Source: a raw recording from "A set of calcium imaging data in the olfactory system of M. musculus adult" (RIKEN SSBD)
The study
Two-photon GCaMP imaging of the living adult mouse olfactory system, from sensory neurons to their axon terminals in glomeruli and mitral/tufted cells. The collection compares activity during nasal airflow and during odors at several dilutions.

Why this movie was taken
It is one full-field odor trial of a series. The mouse is tracheotomized, with artificial sniffing (one cycle per 0.6 s, inferred). GCaMP3 reports calcium in mitral/tufted cells (dendrites in glomeruli, inferred). The odor is hexanoic acid 1:100 (dilution inferred from the file name). Stimulus times are not recorded; onset at about 55 s is inferred from signal timing in sampled trials of the series, and the end is unknown. Both panels show the same 509 x 509 µm field (1.99 µm per pixel). Left: fluorescence in gray. Right: dF/F against the mean of 48-53 s: black no change, red +30%, yellow +80%, white +150% or more, blue -25%, cyan -50%. The 88 frames, 0.429 s apart, run from 39.9 to 77.3 s of an 81 s recording. A 3-frame running mean and spatial smoothing blur fast or fine changes; motion, bleaching and detector offset are uncorrected. Sniff cycles cannot be resolved, and flicker or banding may be aliasing.

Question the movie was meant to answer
Does mitral/tufted cell calcium change around the odor presentation, and if so where, when and in which direction?

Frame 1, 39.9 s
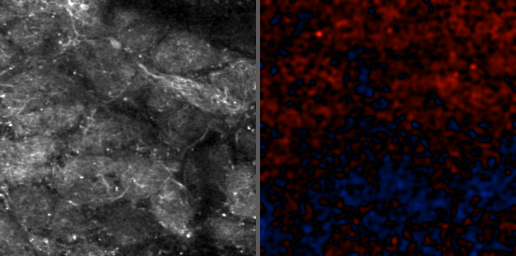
Mitral and tufted cells are resting between odors here, about 15 s before the inferred onset, with their apical dendrites ramifying inside the glomeruli of the olfactory bulb. Each rounded patch of fine, GCaMP3-filled neuropil is probably one glomerulus. Brighter processes running between and into the patches look like dendrite trunks or bundles, and the dark gaps probably hold unlabelled periglomerular cells, glia and blood vessels.

From other work, each glomerulus collects axons of sensory neurons expressing one odorant receptor. Their glutamate depolarizes the mitral/tufted tufts and calcium enters, while periglomerular and short-axon cells restrain or suppress output. Hexanoic acid should therefore excite some glomeruli, and inhibition could lower calcium in others. Airflow alone can also drive sensory neurons, so the artificial sniffs may keep the resting network active.

At this moment no glomerulus stands out as a unit. Calcium signal sits slightly above the later baseline across one half of the field and slightly below it across much of the other, in broad bands that cross glomerular borders. Sniff-coupled activity sampled line by line could contribute, but so could aliasing, tissue motion or drift, so I would not read these bands as glomerulus-specific activity. Resting brightness mostly reflects GCaMP3 expression and dendrite density, and does not rank glomeruli by firing.

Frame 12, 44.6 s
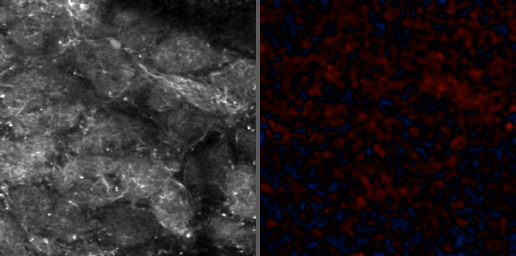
Mitral and tufted cells remain in their pre-odor resting state, with no sustained calcium rise or fall in any glomerulus. The broad imbalance across the field at 39.9 s was mostly gone within a second and has not returned, so it was not a lasting difference in activity between regions.

What remains is weak, brief flicker that follows anatomy. A bright glomerulus at the field's edge is raised to about +6-8% near 42 s, the elongated glomerulus and its oval neighbour to about +5% near 43.8 s, and the patch crossed by the thick dendrite bundle near 41.6 s and again now, after dipping near 42.5 s. In the oval neighbour and the bundle the swings recur roughly every 1.5 s, the beat that a 0.6 s sniff should leave at this frame rate, while the central glomerulus stays flat. Tissue shifts are far too small to explain that contrast, so airflow probably drives some sets of sister cells and not others. Elsewhere, resting glomerular activity is partly airflow-evoked (PMC13116878). The smoothing removes most of such a rhythm, so the true swings are probably larger. They set the resting variability that an odor response must exceed.

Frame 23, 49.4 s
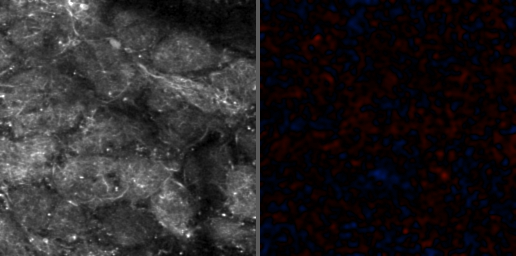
Mitral and tufted cells are still at rest, about 6 s before the inferred odor onset, and no glomerulus holds a calcium rise or fall. The slight elevation around the dendrite bundle at 44.6 s fades within about a second. The elongated glomerulus and its oval neighbour are weakly raised near 46.8 s, but part of the elongated one is now slightly below baseline. The large oval glomerulus beside the bundle dips near 47.6 s and has recovered by now.

Signals that reverse within a few seconds fit activity hovering around a mean better than lasting excitation or suppression. Small shifts between airflow-driven input and local inhibition could probably produce them, as could aliased sniffing or focus changes, so a weak dip here is not evidence of inhibition. The map's growing calm is partly built in, because the baseline window begins at 48 s; it need not mean the network has quieted.

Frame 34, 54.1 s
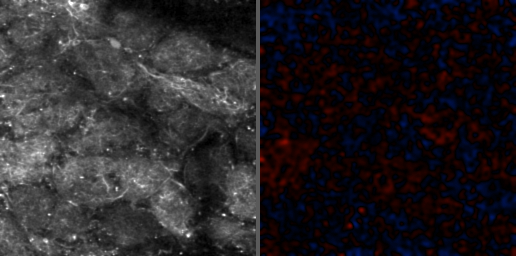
Mitral and tufted cells stay at rest through 54.1 s, with small calcium signals still reversing in place and no glomerulus yet driven by odor. Tufts where the elongated glomerulus meets its oval neighbour are slightly raised near 51.1 s and slightly low by 51.9 s, and the dim glomerulus beside the dark gap dips to about -5% near 53.2 s before recovering.

By 54.1 s the bright glomerulus at the field's edge and part of the dim one below the dendrite bundle are raised by about 3%. The edge patch roughly matches a glomerulus, as shared receptor input to sister cells would predict. However, the same glomerulus reached about +8% near 42 s, well before any odor, so this rise lies inside its resting range.

Airflow-driven input sampled at different sniff phases could probably produce these swings. This is close to the inferred onset, and the running mean could carry a rise slightly early, but nothing here exceeds rest.

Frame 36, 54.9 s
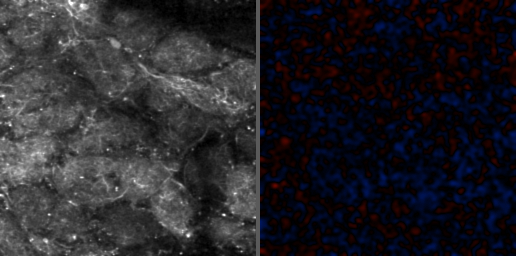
Mitral and tufted cells are still at rest as the inferred odor onset arrives. The bright glomerulus at the field's edge and the dim one below the dendrite bundle are back within about 1% of baseline, whereas tufts driven by successive odor sniffs should probably accumulate calcium, or at least hold it.

The direction has instead reversed weakly. The elongated glomerulus, its oval neighbour and the glomeruli around the dark gap are about 2-5% below baseline, while tissue on the far side of the bundle stays level. Several of these glomeruli also swing most at rest on the roughly 1.5 s beat expected from sniffing, so a low point of the airflow rhythm explains the dip at least as well as local inhibition. It would suggest suppression only if it deepened and lasted.

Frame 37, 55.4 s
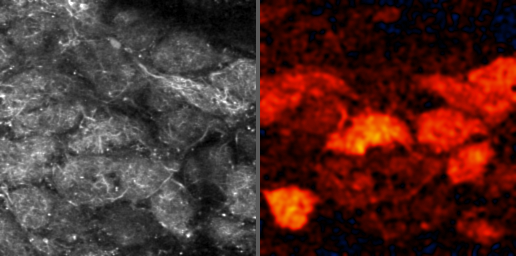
Mitral and tufted cells of a subset of glomeruli have just been excited, together, within a single frame, at the inferred odor onset. Calcium rises to roughly +50% in the central glomerulus above the elongated one and in a rounded one near the opposite edge from the bundle, and to about +25-35% in the dim glomeruli below the bundle and beside the dark gap, around the bundle and its end, and in an arc of neuropil across the field.

The rises fill whole glomeruli and stop at their borders, the same tufts brighten in the raw fluorescence, and the tissue does not shift, so motion or aliasing is unlikely. Hexanoic acid probably activates their receptors, and sensory axon glutamate drives each set of sister tufts. The running mean probably shows only about a third of the step here, and may show it one frame early.

The large oval glomerulus and the bright edge one barely change, at about +5%. The elongated glomerulus, slightly low at 54.9 s, is now raised to about +14%, so that dip was not suppression.

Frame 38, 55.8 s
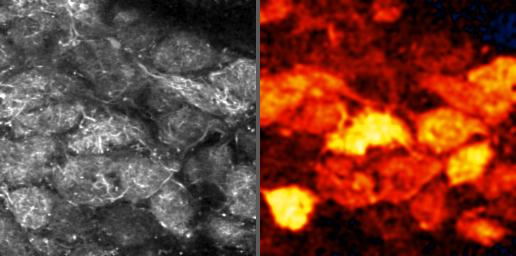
The odor response is spread more widely among mitral/tufted cells, with no suppression visible. The glomeruli that led at 55.4 s still lead: the central and rounded ones reach about +100%, the dim ones beside the dark gap and below the bundle about +75% and +60%, and the elongated glomerulus, its oval neighbour and the one below that neighbour about +30%. A short branch and thin processes at the central glomerulus's margins brighten too, as expected if calcium also rises in dendrites of its mitral/tufted cells.

Strong and weak glomeruli both roughly double, which is what the running mean makes of one abrupt step. The cells were therefore probably driven near their full level within about half a second, and the weak glomeruli need not have started later. Stronger sensory drive probably sets the ranking, with weaker receptor binding or more local inhibition in the elongated glomerulus.

The large oval glomerulus is only near +16% and the tissue-edge one near +7%. Well-labelled neuropil beside the elongated glomerulus stays near +10%, so this is not a uniform brightness change, and GCaMP3 brightness does not predict response.

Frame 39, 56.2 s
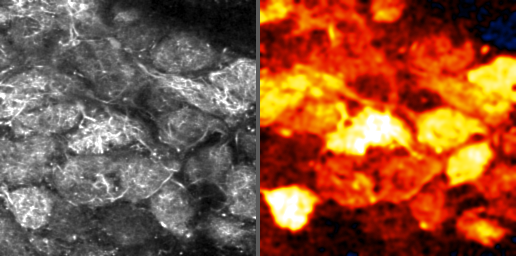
The strongly driven mitral/tufted cells have reached their full response, while weakly driven ones are already falling behind. The central and rounded glomeruli stand near +140%, at the top of the scale in places, and the dim glomerulus beside the dark gap near +108%. Their rise over three frames has the even pattern of one abrupt step passed through the running mean, so it does not show calcium building up sniff by sniff. The dim glomerulus below the bundle and the bundle's end reach about +90-100%, and the arc about +77%.

The elongated glomerulus (+40%), its oval neighbour (+34%) and the one below that neighbour (+39%) gain less than such a step would give, so their calcium probably began to drop within half a second. Adaptation of the sensory input or periglomerular inhibition could do this. In other work glutamate input to single glomeruli adapts at some concentrations and facilitates in others (PMC8059884). The large oval glomerulus does the reverse, more than doubling to about +38%, so its drive is probably still building.

A compact patch of neuropil tucked against the bundle rises only about 13% between strongly active neighbours, which argues against simple spillover. No glomerulus is suppressed.

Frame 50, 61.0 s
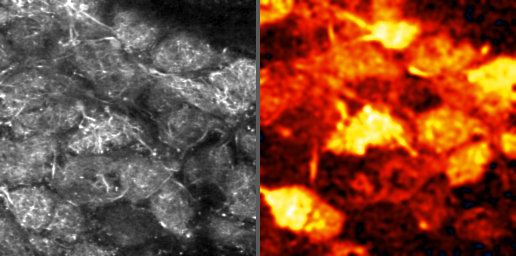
The mitral/tufted response has split in time: the glomeruli that led are fading at different rates, while others are recruited late. The elongated glomerulus peaked by 56.2 s and is down to about +15%; its oval neighbour and the one below it have slid from about +35-40% to near +20%, and the arc from about +84% to +33%. The central and rounded glomeruli decline slowly and stay near +100-115%.

The large oval glomerulus climbed to about +65% by 58 s and holds near +55-60%. A dim glomerulus at the tissue edge rises from about 57 s, passes +70% by 58.4 s and +100% by 60.5 s, along with thin processes leading to it, probably its mitral/tufted dendrites. A hidden neighbour of the rounded glomerulus follows from about 58 s, reaching roughly +60% and emerging in raw fluorescence too. The surrounding anatomy does not shift, so a focus change is unlikely.

Receptor adaptation, synaptic depression or growing inhibition could cause the fading. Late recruitment could reflect drive that builds over sniffs, as slow glutamate rises in some glomeruli do, including to hexanoic acid (PMC8059884), or release from inhibition. No glomerulus is clearly suppressed.

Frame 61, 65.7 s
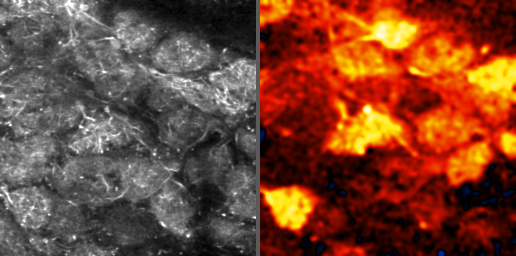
Mitral/tufted cells of one late-recruited glomerulus are falling silent while most others stay active, so glomeruli end their responses on separate schedules. The rounded glomerulus's neighbour peaks at about +65% near 61.4 s and drops to about +13% by now, fastest after about 63 s, and dims in raw fluorescence too. A thin process beside the elongated glomerulus follows the same course, from about +58% near 60.5-61.4 s to about +13%. It could be a dendrite of the same cells, though no connection is visible.

The rounded and central glomeruli decline only slowly, staying near +85%, and the dim pair slips modestly. The tissue-edge glomerulus stays above +100%, while the one adjoining it still gains slightly. GCaMP3 typically decays within about a second, so these plateaus imply continuing input or firing, not lingering indicator signal.

Adaptation or growing inhibition could end the brief response; odor offset is unlikely while the strongest glomeruli hold. Negative specks near the dark gap and elongated glomerulus are too small and patchy to show suppression.

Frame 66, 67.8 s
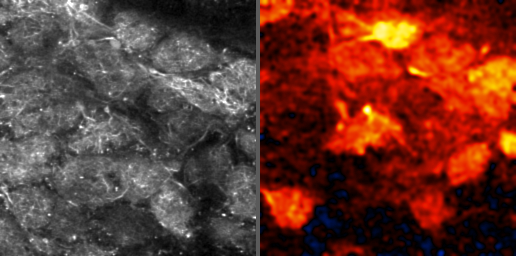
Mitral/tufted cells of most strongly driven glomeruli are now losing their excitation together. The central and rounded glomeruli hold near +80% until about 67 s, then fall to about +50% and +40% by 67.8 s, dimming in raw fluorescence too. The dim glomerulus below the bundle (from about +46% to +22%), the one at the bundle's end, the large oval one and the one adjoining the tissue edge drop over the same frames. Differences of one frame among them could come from line-by-line scanning. A drop shared by separate glomeruli probably reflects sensory input being withdrawn, most likely odor offset, with calcium clearing at about GCaMP3's known pace.

The tissue-edge glomerulus eases only to about +90%, so its cells keep some drive or after-activity. A spot at the central glomerulus's apex also stays near +120%, possibly a dendrite or small cell body.

The bundle (about +37%) and the glomerulus below the elongated one's oval neighbour (about +25%) do not join the fall. The latter has been active since onset and is swinging within its usual range, so it is persisting, not newly recruited. Patches beside the rounded glomerulus dip by only about 4%, too little to call suppression.

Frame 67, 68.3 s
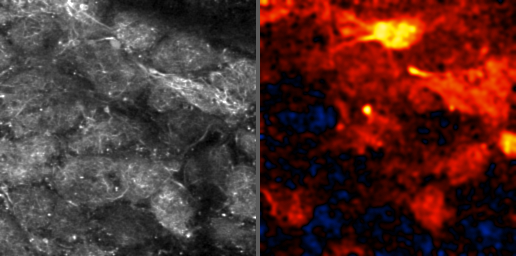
Mitral/tufted cells across most responding glomeruli are now losing excitation together, which strengthens the case for odor offset. Within one frame the central glomerulus falls from about +50% to +22% and the rounded one from about +40% to +16%. The large oval glomerulus and the one adjoining the tissue-edge glomerulus drop to roughly +15-20%, the one at the bundle's end to about +35%, and the dim glomerulus below the bundle nears baseline. With sensory drive gone, calcium is probably being extruded, at a pace plausible for GCaMP3.

The tissue-edge glomerulus stays near +80%, the bundle near +35% and the glomerulus below the oval neighbour near +25%, so some sets of cells do not depend on the input that has just stopped, or outlast it. The spot at the central glomerulus's apex also stays near +100% and now stands apart with a short stalk into the glomerulus. Roughly 12 µm across, it is probably a superficial tufted cell body and dendrite, still firing or clearing calcium slowly.

Shallow dips of about 3% appear in neuropil beyond the central glomerulus. Post-odor inhibition is possible, but they are still within resting variation.

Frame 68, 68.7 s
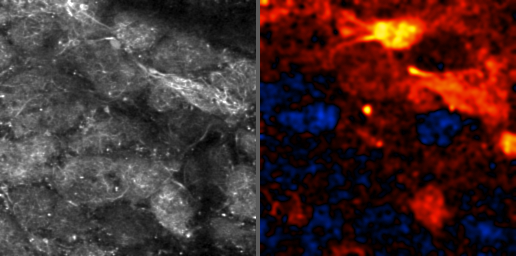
Mitral and tufted cells of most early responders have now nearly finished their odor response, and those of two glomeruli have dropped below their pre-odor level: the dim one below the bundle (about -6%) and the patch beyond the central glomerulus (about -8%). Both decreases fill their patches, stop at the borders and already exceed the 2-3% dips these glomeruli showed at rest. This shape fits a change shared by sister tufts better than drift or bleaching. The dim glomerulus was strongly excited, so inhibition recruited by its own activity, or adapted sensory input, probably outlasts the excitation. Detector offset left in the signal would, if positive, make the true fractional dip larger. The dips must persist to count.

The central, rounded and large oval glomeruli and the dim one beside the dark gap are within about +10% of baseline, strengthening the case for odor offset. The tissue-edge glomerulus, the bundle and its tapered tip, and the glomerulus below the oval neighbour stay raised. The central glomerulus's apical spot also persists; its stalk has lost most of its calcium signal but can still be traced in raw fluorescence, as a dendrite emptying before its cell body would look.

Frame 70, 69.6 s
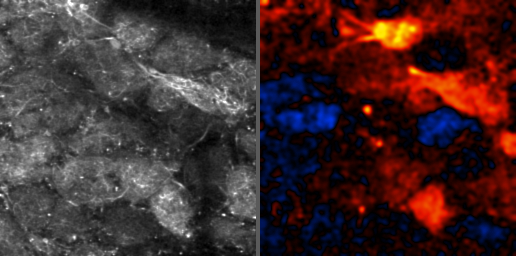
Mitral/tufted cells of the dim glomerulus below the bundle remain below their pre-odor level, and the dip is now slightly deeper (roughly -10%) and more complete. A drop that has lasted about a second, follows the glomerular outline and is several times larger than resting variation strengthens the case for suppression, while the neighbouring bundle stays near +35%. Periglomerular inhibition, spike afterhyperpolarization or reduced airflow-driven input could cause it. In other work, falls in mitral/tufted calcium nearly always came with falls in glutamate input (PMC8059884), which favours reduced input. A curved process at its margin stays sharp in raw fluorescence, which argues against a focus shift.

The second glomerulus-sized patch, beyond the central glomerulus, persists near -11% and is an equally good case. Fainter negative specks now gather in the glomerulus beside the dark gap and the large oval one between the tissue-edge glomerulus and the bundle, but both average about zero.

The tissue-edge glomerulus has slipped to about +65%, while the one below the oval neighbour has climbed to about +37%. The oval neighbour itself rises weakly, to about +13%. The apical spot fades, as calcium clears or firing slows.

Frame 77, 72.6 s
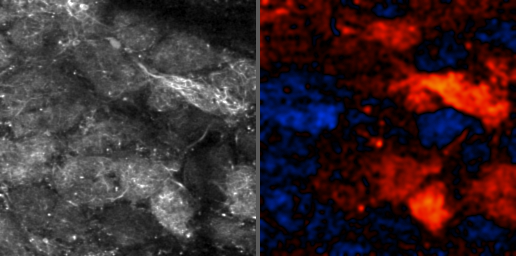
Mitral and tufted cells have entered a post-odor phase in which late excitation, decay and suppression coexist in different glomeruli. The tissue-edge glomerulus and its thin processes wind down, from about +65% to +20% over three seconds. That is slower than the central glomerulus's fall, so firing there probably tapers rather than stopping abruptly. A small glomerulus at the field's edge past the dark gap falls from about +40% to baseline, while the one at the bundle's end holds near +20%.

The bundle keeps swinging around +40%, although its tapered tip fades from about +64% to +14%. The compact patch against the bundle climbs from about +18% to +30% near 71.7 s. The glomerulus below the oval neighbour reaches about +40%, and the oval neighbour and the bright edge glomerulus beyond the dark gap rise to roughly +15%. Rebound or release from inhibition could drive these gains, as could airflow-driven input now that the odor is probably gone.

The dim glomerulus below the bundle and the patch beyond the central one stay near -9% and -11%. Four seconds of glomerulus-shaped decrease favours lasting inhibition or reduced input over brief afterhyperpolarization.

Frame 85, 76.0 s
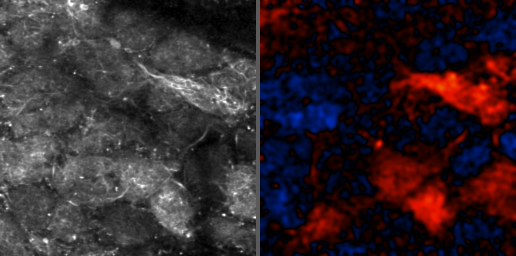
Mitral and tufted cells are drifting back toward rest, but on separate schedules, and one glomerulus is newly active. Cells in the dim glomerulus below the bundle recover from suppression: the dip holds near -7 to -9% until about 74.3 s, then shrinks to about -3% by 75 s. Recovery after some six seconds fits fading inhibition or returning airflow-driven input better than bleaching, which would not reverse. The patch beyond the central glomerulus stays near -9%, and the one beside the dark gap becomes a more coherent shallow dip (about -5%), so suppression ends locally too.

The tissue-edge glomerulus reaches baseline by about 75 s. The bundle eases to about +25-30% and the glomerulus below the oval neighbour to about +30%, while the compact patch against the bundle nears baseline.

From about 74.3 s, a glomerulus beside the rounded one climbs to about +15% and emerges in raw fluorescence. It occupies the place of the hidden neighbour that fell silent near 65 s, so the same cells are probably firing again through rebound, release from inhibition or spontaneous activity.

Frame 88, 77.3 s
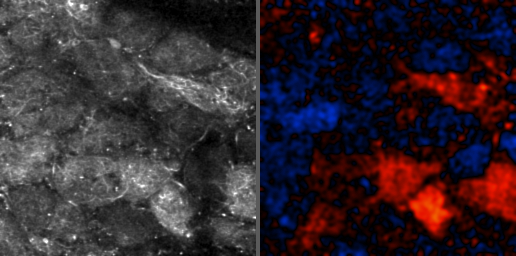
Mitral and tufted cells have not returned to a common resting state when the movie ends, about 10 s after the apparent odor offset. The bundle and the glomerulus below the oval neighbour are still near +30% at 76.4-76.9 s, with the oval neighbour and the bright edge glomerulus near +15%. These are the glomeruli that carried the roughly 1.5 s sniff beat at rest. In the bundle and the one below the oval neighbour the beat is now about twice as large, so renewed or enhanced airflow-driven input probably contributes to their prolonged activity.

At 77.3 s the bundle drops to about +15% while the other three rise by about 6%. That shift, down on one side of the field and up on the other, resembles 39.9 s. The first and last frames are smoothed less, so they probably expose the sniff phase, and the drop need not mean that bundle firing is ending.

The patch beyond the central glomerulus stays near -11%, the glomerulus beside the dark gap is shallowly low (about -7%) and the large oval one slightly so. The dim glomerulus below the bundle stays within a few percent of baseline, so its recovery holds. The rounded glomerulus's neighbour is still near +12%.

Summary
Mitral and tufted cells send tufts into glomeruli, where sensory axons sharing one receptor excite them and local interneurons can restrain them. Sister cells should therefore change together, and here calcium mostly did follow glomerular outlines. From 39.9 to 54.9 s the tufts rested; several glomeruli, but not the central one, swung by a few percent on a 1.5 s beat that fits aliased sniffing, so airflow probably drives them. At 55.4 s many glomeruli were excited at once. The central and rounded ones reached about +140% in what was probably one abrupt step, while the arc and elongated glomerulus soon faded. The tissue-edge glomerulus and the rounded one's neighbour built up only from about 57-58 s, and the neighbour was nearly silent by 65.7 s. From about 67 s most early responders lost calcium together, probably because sensory drive ended. The tissue-edge glomerulus stayed active until about 75 s. At least two glomeruli dipped below baseline while the bundle and the glomerulus below the oval neighbour stayed raised. No common resting state had returned by 77.3 s.

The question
Yes: calcium changes strongly, and the movie answers clearly for excitation. It starts at 55.4 s, is full in the strongest glomeruli by 56.2 s, is widespread at 61.0 s and collapses between 67 and 68.7 s. It is strongest in the central, rounded, tissue-edge, dark-gap and bundle-end glomeruli. Raw fluorescence brightens too, and the tissue hardly shifts. Onset and collapse fall at the same times in two repeat trials of this field, as a timed odor would require.

Decreases are smaller but real, and appear after the odor: about -10% in the dim glomerulus below the bundle and the patch beyond the central one. Resting dips in these two reach only 2-3%, and both decreases recur in the repeats, so bleaching or chance flicker is unlikely. Whether inhibition or reduced input causes them is not shown. Without recorded stimulus times or a blank trial, odor causation and the offset remain inferred.

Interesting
1. The dim glomerulus below the bundle switched from strong excitation to a decrease lasting about six seconds, while the bundle beside it stayed raised. The repeats dip equally deeply, but one recovers within about three seconds. This could mean lasting local inhibition or adapted sensory input. I am confident of the dip, unsure of its cause. Sensory-axon imaging and local GABA receptor block would separate these.

2. The tissue-edge glomerulus reached its plateau several seconds late and outlasted the early responders. In the repeats it is near full within one to two seconds of onset and decays sooner, so the delay is not a fixed receptor property. Weak drive building over sniffs, changed inhibition or changed odor delivery could explain it. Dilution series, varied odor durations and sensory-axon imaging could test these.

3. The glomerulus below the oval neighbour was excited at onset (+39%), sagged to about +20% during the odor, and rose to about +40% only after the collapse. In both repeats it also rises as the odor response collapses, and in one it first falls to about -10% during the odor. I am confident this is tied to odor offset. It could be rebound, release from inhibition, or airflow drive returning, since its sniff beat doubles. Airflow on/off trials, blank trials and sensory-axon imaging would help.

